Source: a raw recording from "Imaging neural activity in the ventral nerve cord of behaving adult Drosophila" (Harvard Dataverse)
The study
The authors open the dorsal thorax of adult flies to image the nerve cord by two-photon microscopy while the legs move freely on an air-supported ball, recording neural populations and sparse neuron classes.

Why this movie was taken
One of many trials made to assess the functional properties of the descending neuron pair DNa01 (split-GAL4 SS00731); it was not chosen for its content and has no control group. Left: x-z cross-section of the neck connective, 0.166 µm/px horizontally; vertical is depth, scale unknown, and optics elongate spots. Cyan: GCaMP6s (calcium); red: tdTomato (activity-independent); white: both. Cyan rising relative to red reports calcium; shared shifts or changes suggest tissue motion, which is uncorrected. Spots are not individually identified, may include other axons, and fly left/right is unrecorded. Right: infrared side view, one snapshot per frame (steps and walking direction unresolved); yellow is a computed tint for pixels that moved during that frame; black where video is missing (it covers 1.3-233.5 s). 350 frames, 0.669 s apart, each averaging two scans, smoothed, fixed contrast. Air puffs at 67.1, 112.1, 114.9, 156.8, 160.4, 206.6 and 216.5 s; behaviour is otherwise spontaneous.

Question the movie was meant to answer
Does calcium in these axons change over the trial, and is any change related to the fly's movements?

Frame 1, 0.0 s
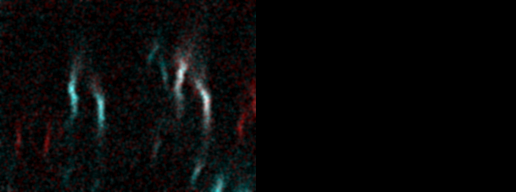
DNa01 is a pair of descending neurons, one on each side, whose cell bodies and dendrites lie in the brain and whose axons run down the neck connective to the ventral nerve cord, where they can influence the leg motor circuits. In electrical recordings from walking flies, DNa01 firing predicts steering: rotation follows the difference between the right and left cells, and the neuron falls silent when the fly briefly stops (PMC12279373). When an axon fires, voltage-gated channels admit calcium. GCaMP6s binds it and brightens, then fades over a second or more, so it blurs individual spikes into bursts. tdTomato shares the tissue's movements but ignores calcium, so a GCaMP rise without a tdTomato rise is the sign of activity. The experiment asks whether such rises track spontaneous leg movements or responses to air puffs.

The cut connective shows four prominent axon profiles in two groups, but these are probably only two axons, each caught in two positions as the tissue shifted between the two averaged scans. The copies in both groups, and the tdTomato-only streaks on one flank, are displaced sideways by nearly the same distance, about 4.5 µm. One main axon per side fits the DNa01 pair. This driver line can also label extra descending and ascending neurons (PMC12279373), and the fainter GCaMP profile between the axons may be one. One axon is dominated by GCaMP while the other carries both markers strongly, which could reflect unequal calcium or unequal expression. Behaviour is not yet recorded, so this is a starting reference, not proof of rest.

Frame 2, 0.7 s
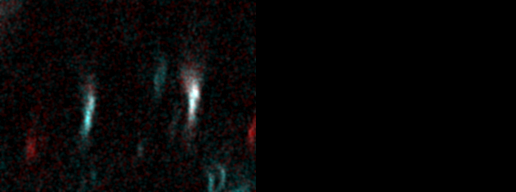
The connective has probably held steadier over this interval, so each axon now appears once. The four profiles of the first frame have become two, with almost the same side-to-side spacing as before, as expected if each axon had been caught in two positions. One main profile per side fits the DNa01 pair, though it does not prove identity.

The axon carrying both markers looks brighter, but its GCaMP and tdTomato keep the same proportion as before, as expected when two scans overlap, so this is not evidence of calcium entry. The other axon remains dominated by GCaMP, and the faint GCaMP profile between them also appears once. What moved the neck is unknown, because behaviour is not yet recorded.

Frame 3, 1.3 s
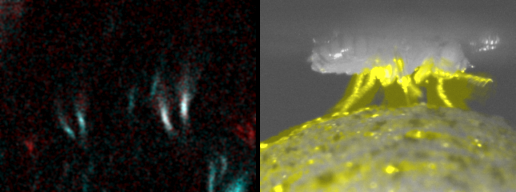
The fly is actively moving its legs as the behaviour record begins: several legs and the ball's surface beneath them changed position during this frame, which suggests walking, though a single snapshot can't show steps or direction. The neck connective is shifting at the same time. Both main axons appear twice again, with similar sideways offsets, and the fainter GCaMP profile between them seems to double too. This supports the earlier reading of one axon per side caught in two positions, and it argues against extra labelled axons.

Leg and thoracic muscle contractions probably tug the nerve cord and neck through the opened thorax, but one coincidence cannot establish that. Each axon copy is dimmer because its signal is split between two positions, so this is not a fall in calcium. The GCaMP-rich tissue at the deep flank has probably shifted further into the section. No GCaMP rise independent of movement is clear, so DNa01's activity during this movement remains unresolved.

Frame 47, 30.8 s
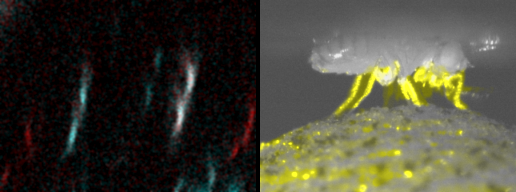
The two axons change calcium in opposite directions during a long bout of walking, the first sign of activity separate from tissue motion. From about 5 to 13 s the ratio of GCaMP to tdTomato (arbitrary units) climbs in the GCaMP-rich axon from about 1.5 to 2.7, while it falls in the axon carrying both markers from about 1.0 to 0.7. The trend then reverses: by 23–26 s the dual-marker axon has risen to about 1.15 and the other has eased to about 2.0. Motion should affect both markers alike, and it would hardly raise the ratio on one side while lowering it on the other. Opposite changes suit a steering pair, since rotation in other flies follows the right-left difference in DNa01 firing (PMC12279373). Walking direction is unresolved here, so that reading is a guess.

The legs step and the ball turns at every sampled moment, slowing only around 30 s, so neither axon's calcium simply reports that the fly is walking. At 30.8 s the ratio has slipped a little in both as the ball slows. Both axons repeatedly split or bend together, confirming that the connective keeps moving with the active fly.

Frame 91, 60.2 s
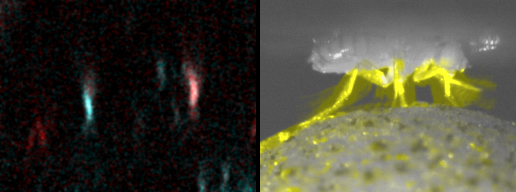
Both axons lose calcium when the fly stops walking and regain it when walking resumes, the clearest link so far between these neurons and behaviour. A pause of about a second near 31 s, and another slowing near 33 s, already cost both some GCaMP, which returned with walking. At about 41 s the ball comes to rest, but the forelegs, beneath the rounded head, sweep until about 45 s, probably grooming. GCaMP falls steeply in both axons during those sweeps, covering half its drop within about 2 s, and stays low while all legs are planted from 46 to 53 s. Drive to these axons therefore seems tied to walking rather than to leg movement in general. tdTomato persists, and the faint GCaMP profile between the axons keeps its brightness, which argues against a general loss of focus. The deep GCaMP-rich tissue at one flank instead brightens during the sweeps, perhaps because it holds neurons active in grooming, though the edge of the section cuts it.

Movement returns at 53.5 s. The GCaMP-rich axon rises at once and is strong by 57 s, while the other starts about 0.7 s later and stalls at about half its walking level. A shared rise suggests a common walking-related drive; the unequal recovery could reflect steering. No puff has occurred, so this is spontaneous, but the slow indicator cannot show whether calcium or movement leads.

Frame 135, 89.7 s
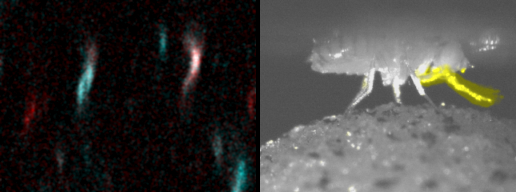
The two axons again follow different courses while the fly keeps walking, and both then begin to lose calcium as it stops. In the axon carrying both markers the ratio is about 0.65 just before the first puff at 67.1 s and about 0.9 within 2 s after it, as the ball speeds up; over the same seconds the GCaMP-rich axon does not rise but declines, from about 2.2 at 65 s to about 1.5 by 72 s. The fly was already walking, so the puff did not start this bout, but it may have altered the balance between the axons, perhaps through a turn; a single coincidence cannot show that.

From 75 to 87 s both axons become calcium-rich as walking grows steadier, the dual-marker axon reaching near balance and the other its strongest level of this bout. The ball stops at about 89 s and the forelegs sweep beside it, probably grooming. Both axons are already losing GCaMP by 89.7 s, as they did in the sweeps at 41–45 s. Residual GCaMP fits a recent stop and slow indicator decay. The axons often double during walking, consistent with leg movements tugging the connective.

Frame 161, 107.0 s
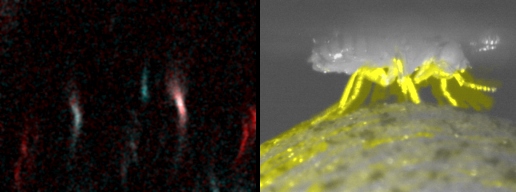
Both axons fall quiet as the fly rests, then begin to take up calcium again as it moves off, repeating the earlier stop-and-restart pattern. Foreleg sweeping ends by about 92 s, and with all legs planted and the ball still GCaMP sinks until both axons are tdTomato-dominated, from about 96 to 104 s. A fall over several seconds fits reduced firing, calcium clearance and slow GCaMP6s unbinding. The GCaMP-rich profile between them persists, so a general loss of GCaMP detection is unlikely.

During this rest the connective shifts in depth about every 2.7 s, at 94.3, 97.0, 99.7 and 102.4 s, while a small structure moves under the head, probably the proboscis. Neither axon gains GCaMP with these shifts, which serves as a built-in check that tissue motion alone does not produce the rises.

Legs and ball first move at 105.0 s, and both axons begin to rise within a frame. By 107 s, with every visible leg moving, each has regained only about a third of its walking level, the two in step; the dual-marker axon is still tdTomato-tinged. This precedes the 112 s puff, so the restart is probably spontaneous. A shared walking-related drive is now better supported, though whether it commands movement or reports it remains open.

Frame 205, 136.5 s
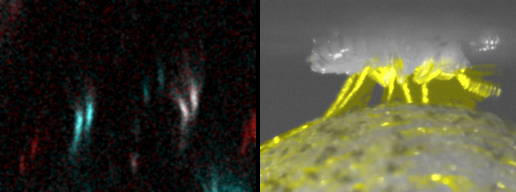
Both axons complete their recovery as the fly walks, then drift apart. By 110–111 s the GCaMP-rich axon is strong and the other near balance, so the rise was essentially done before the first puff at 112.1 s. Around that puff the fly slows rather than speeds up: the ball nearly stops and a hindleg lifts backward, and the dual-marker axon slips slightly. After the second puff, at 114.9 s, the fly moves vigorously and this axon climbs from about 0.8 to 1.2 by 120 s while the other stays level. The puff may have favoured one axon, but the fly was already active and no single response shows cause.

At 117 s the whole connective lurches in depth: both axons appear at two levels and the fibre between them bends, while the forelegs reach outward. This was probably a strong body contraction, perhaps a response to the puffs.

From 120 to 130 s the axons exchange again under sustained walking: the dual-marker axon falls from about 1.2 to 0.9 while the GCaMP-rich one climbs from about 2.0 to 2.4. The former then holds near balance through 136.5 s. Opposite changes cannot come from a shared drive or shared motion, so part of each axon's input is separate; steering is a plausible reason, although walking direction is unresolved.

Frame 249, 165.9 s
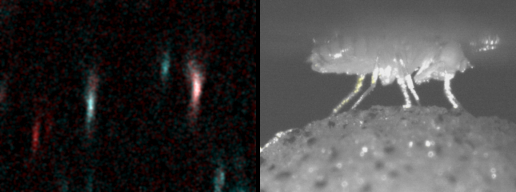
The axons part company before the fly stops, and two puffs are then followed by rises on opposite sides. From 142 s, during vigorous walking, the dual-marker axon starts to lose calcium, and by 147.8 s its ratio has more than halved, from 1.1 to 0.45, while the other stays GCaMP-rich. The ball slows and pauses between 146 and 151 s, but the decline began before that, so stopping alone cannot explain it. From about 149 to 153 s the pattern reverses: the dual-marker axon regains some GCaMP while the other fades. Shared motion cannot do this; a change in steering could.

The ball is still for a moment at 156 s with the hindlegs shifting. Movement resumes around the puff at 156.8 s, and the GCaMP-rich axon rises briefly, from about 1.4 to 2.1 at 158 s, while the other is unchanged. After another pause, the puff at 160.4 s is followed by vigorous movement, and now the dual-marker axon climbs from about 0.7 to full balance by 162 s with little change in its partner. Puff-associated movement is therefore accompanied by clear but one-sided calcium rises, perhaps from turns in different directions; cause and direction are unresolved.

The fly stops at about 163 s and both axons fade, with tdTomato again dominating the dual-marker one at 166 s. The connective shifts in depth near 164 s without any gain in GCaMP.

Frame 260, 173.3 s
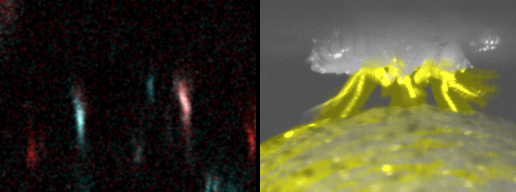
Both axons lose calcium while the fly rests, then begin to regain it as a spontaneous bout of movement starts, more than 10 s after the last puff. From 166 to 171 s the legs stay planted on a still ball, and GCaMP fades relative to tdTomato in both axons. The GCaMP-rich one becomes nearly grey and the other clearly tdTomato-dominated, consistent with reduced firing and slow indicator decay.

Legs and ball first move at 171.3 s, and the GCaMP-rich axon is already rising by 172 s. By 173 s, with every visible leg in vigorous motion, it has regained about 40% of the way to its walking level, while the other has only begun. At 105 s the two rose in step, and after the 160.4 s puff the dual-marker axon led, so which axon leads differs between bouts.

The rest period again provides a useful check. The connective shifts in depth at 167–168 s with the legs planted, along with a small movement under the head, probably of the proboscis, yet neither axon gains GCaMP. Tissue motion alone therefore probably does not produce the rises. Movement and calcium return too closely together to say which leads.

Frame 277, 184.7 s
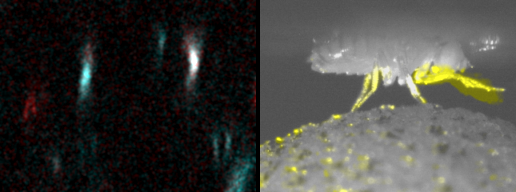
The dual-marker axon completes its recovery soon after the bout begins, so both axons are now calcium-rich. It was tdTomato-dominated at 173 s, near balance by 175 s and slightly GCaMP-favoured from 176 to 181 s, while the other stayed GCaMP-rich. In this bout it trails its partner by about a second, which suggests later or weaker drive, though unequal indicator expression could also delay a visible rise.

The fly walks vigorously, hesitates briefly at about 179 and 181 s, and walks on until about 184 s. Those hesitations, each under a second or so, leave GCaMP strong in both axons, as expected when the indicator is slower than the pause. At 184.7 s the ball is nearly still and the forelegs are raised and sweeping, probably grooming. GCaMP is still strong in both, so either firing outlasts walking or the slow indicator has not yet decayed. The intense white of the dual-marker axon at 183–185 s reflects its single, undivided image, because both markers brighten together.

At 179 s the connective lurches without a nearby puff, so such lurches need not be puff-evoked.

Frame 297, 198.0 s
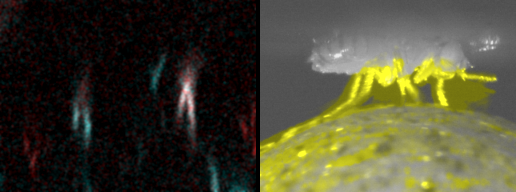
Both axons lose calcium while the fly is still sweeping its forelegs, which supports the view that their drive follows walking more closely than leg movement in general. From 185 to 187 s the ball is still and the forelegs sweep through the air, probably grooming, yet GCaMP has already fallen in both axons and tdTomato dominates the dual-marker one. The strong GCaMP at 184.7 s was therefore probably slow indicator decay after walking. Similar fading with only the forelegs moving occurred at 41–45 and 89–92 s. Light-field imaging of the fly brain likewise found activity rising broadly in walking but not in grooming (PMC6395010).

With all legs planted from 188 to 193 s, GCaMP sinks further. The connective shifts in depth at about 191 s, with slight movement under the head, without restoring it, again arguing against a motion artefact.

Legs and ball move again from 194.0 s, with no puff since 160 s. The GCaMP-rich axon flickers upward first but then holds, while the dual-marker axon climbs steadily and is near balance by 198 s; the two recover roughly together. Neither rises before the first visible movement, although indicator delay could hide earlier firing.

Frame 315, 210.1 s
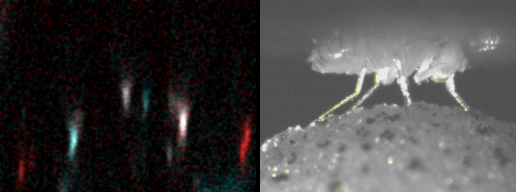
The two axons regain calcium one after the other around the 206.6 s puff, the dual-marker one first, so the order of recovery is not fixed by indicator expression. Walking, and with it GCaMP in both axons, peaks near 200 s. It stops by about 201 s, and this time it is the hindlegs that sweep, stretching out behind the body, perhaps grooming the abdomen, before one is left raised. GCaMP falls in both axons from about 201 s onward, as it did during foreleg sweeps, so hindleg sweeping does not sustain it either. A depth shift at 203–204 s, with movement under the head, does not restore it.

At 206.1 s legs and ball move while GCaMP is still low. The puff falls at about the same moment, leaving its role in the restart open. By 208 s the dual-marker axon favours GCaMP while the other stays pale; by 210 s, with the fly still again, the GCaMP-rich one has risen and the former has slipped back. This resembles the one-sided rise after the 160.4 s puff, and could reflect a turn, but walking direction is unresolved.

The extra medial profile at 210 s, carrying both markers, is probably another fibre brought into the section by the shift in depth; this driver line can label additional descending and ascending neurons (PMC12279373).

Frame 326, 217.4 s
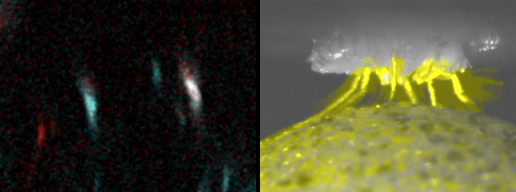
Both axons lose some calcium during a brief rest, then regain it one after the other as the fly walks again. From 211 to 213 s the legs are planted on a still ball, and GCaMP fades relative to tdTomato, most clearly in the dual-marker axon. The other pales but stays GCaMP-tinged, as expected if a pause of a few seconds leaves calcium or indicator incompletely cleared.

Legs and ball move from 213.4 s with no puff since 206.6 s, so this restart is probably spontaneous. The dual-marker axon begins to rise in that first moving frame and is near balance by 215.4 s, while the other stays pale until about 216 s and becomes strongly GCaMP-rich only at 217.4 s, after the 216.5 s puff. The puff may have added to that late rise, but the dual-marker axon's lead of more than 2 s began without it. A puff is therefore not needed for this order, and a spontaneous turn, or simply separate drive to each side, could produce it. Neither axon rises visibly before movement, although indicator delay could hide earlier firing.

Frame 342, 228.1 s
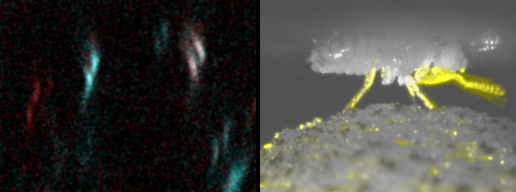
Both axons stay calcium-rich through sustained walking, with no lasting separation this time. The GCaMP-rich one finishes its rise by about 219 s and the other holds near balance from 218 to 225 s. At 225–226 s both dip slightly, just after the ball slowed for a frame, and both are back at their earlier level by 227.5 s. The dip is shared and brief, so it fits a momentary fall in common walking drive, or the lurch of the connective at that time, better than a separate change in one axon. Unlike at 142–153 s, nothing here calls for a steering explanation.

By 228 s the ball is nearly still and the forelegs sweep beside it, probably grooming. GCaMP remains strong in both so soon after walking, as slow indicator decay would predict, though each has begun to slip.

The connective lurches at 221 and 225 s, more than 4 s after the puff, so these are not prompt puff responses. A medial profile carrying both markers appears at 223 s, probably another labelled fibre brought into the section.

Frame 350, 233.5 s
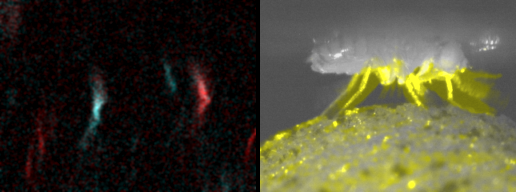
Both axons lose calcium as the fly settles, and at the renewed movement only the GCaMP-rich one shows a possible early recovery. From 228 to 230 s the forelegs, beneath the rounded head, sweep beside a still ball, probably grooming. GCaMP is already fading in both axons, as in the foreleg sweeps at 41–45, 89–92 and 185–187 s, while the deep GCaMP-rich tissue at one flank brightens. By 231 s all visible legs are planted, the dual-marker axon is strongly tdTomato-dominated, and the other is pale, again fitting slow clearance after walking.

The legs stir slightly at 232.8 s, and legs and ball move vigorously at 233.5 s, 17 s after the last puff, so this restart is probably spontaneous. The GCaMP-rich axon has regained a little GCaMP while the other has not, as at 53.5 and 171 s. With only one moving frame before the record ends, this is a hint rather than a measured order, and indicator delay could hide earlier firing.

The medial profile carrying both markers returns at 230–231 s as the connective shifts in depth, supporting another labelled fibre. That shift raises GCaMP in neither axon.

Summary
DNa01 neurons carry signals from the brain through the neck to the leg circuits of the nerve cord. Firing admits calcium, which GCaMP6s reports with a lag, while tdTomato shows what tissue motion alone does. Two main axons, one per side and probably the DNa01 pair, gained and lost calcium repeatedly as the fly alternated between walking and stopping. Calcium fell in both during stops at about 41–53, 89–105, 163–171, 184–194, 201–205, 210–213 and 228–233 s. It returned after movement resumed at 53.5, 105, 171, 194, 206 and 213 s. Most of each fall took a few seconds, consistent with calcium clearance and slow indicator decay. Neither axon always recovered first: the GCaMP-rich one led at 53.5 and 171 s, the two rose roughly together at 105 and 194 s, and the axon carrying both markers led at 206 and 213 s. During walking they also changed in opposite directions, most clearly at 5–26, 120–130 and 142–153 s. The connective shifted throughout, and the four profiles at 0 s were two axons imaged in two positions.

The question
Yes, in this trial. Calcium changes in both axons and follows walking: the mean GCaMP/tdTomato ratio is about 1.7 times higher with the ball moving than still in the GCaMP-rich axon and 1.5 times in the other, and each ratio matches ball motion best about 1.3 s later. At 165.9 s the fly stands almost still and tdTomato dominates the dual-marker axon; at 198.0 s it walks and GCaMP has returned to both. Connective shifts during rest (94–102, 167–168, 191, 203–204 s), with small movements under the head that are probably the proboscis, raised GCaMP in neither, so motion alone is an unlikely cause. Another fly from the same dataset shows the same loss of calcium at stops. The relation is imperfect: at 60.2 s the fly walks while one axon stays low. In six restarts neither axon rose clearly before the first moving frame, but indicator delay hides whether firing leads. The puffs at 156.8, 160.4 and 206.6 s were followed by rises mainly in one axon at a time. Puff effects, steering and causation remain unresolved.

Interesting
First, calcium fell while the legs kept sweeping over a still ball, the forelegs at 41–45, 89–92, 185–187 and 228–230 s and the hindlegs at 201–202 s, probably grooming. DNa01's drive seems to follow walking rather than any leg movement, in line with brain-wide activity that rises in walking but not grooming (PMC6395010). I am fairly confident of the fall; longer grooming bouts, outlasting indicator decay, would test the cause.

Second, the opposite changes during walking mean that the axons' drives are partly separate. In recordings from other flies rotation follows the right-left difference in DNa01 firing (PMC12279373), so steering is the natural guess, and a walking bout in another fly of this dataset shows even stronger opposition. I am moderately confident of the opposition but not of its meaning here; ball-rotation tracking with identified left and right axons would test it.

Third, not everything labelled behaves alike. A GCaMP-rich medial fibre kept its brightness when both main axons faded, and deep GCaMP-rich tissue at one flank brightened during foreleg sweeps. This driver line can label additional descending and ascending neurons (PMC12279373), so these may be other cells with different activity, or fibres moving in and out of the section. Confidence is low; tracing them and measuring motion-corrected signals would help.

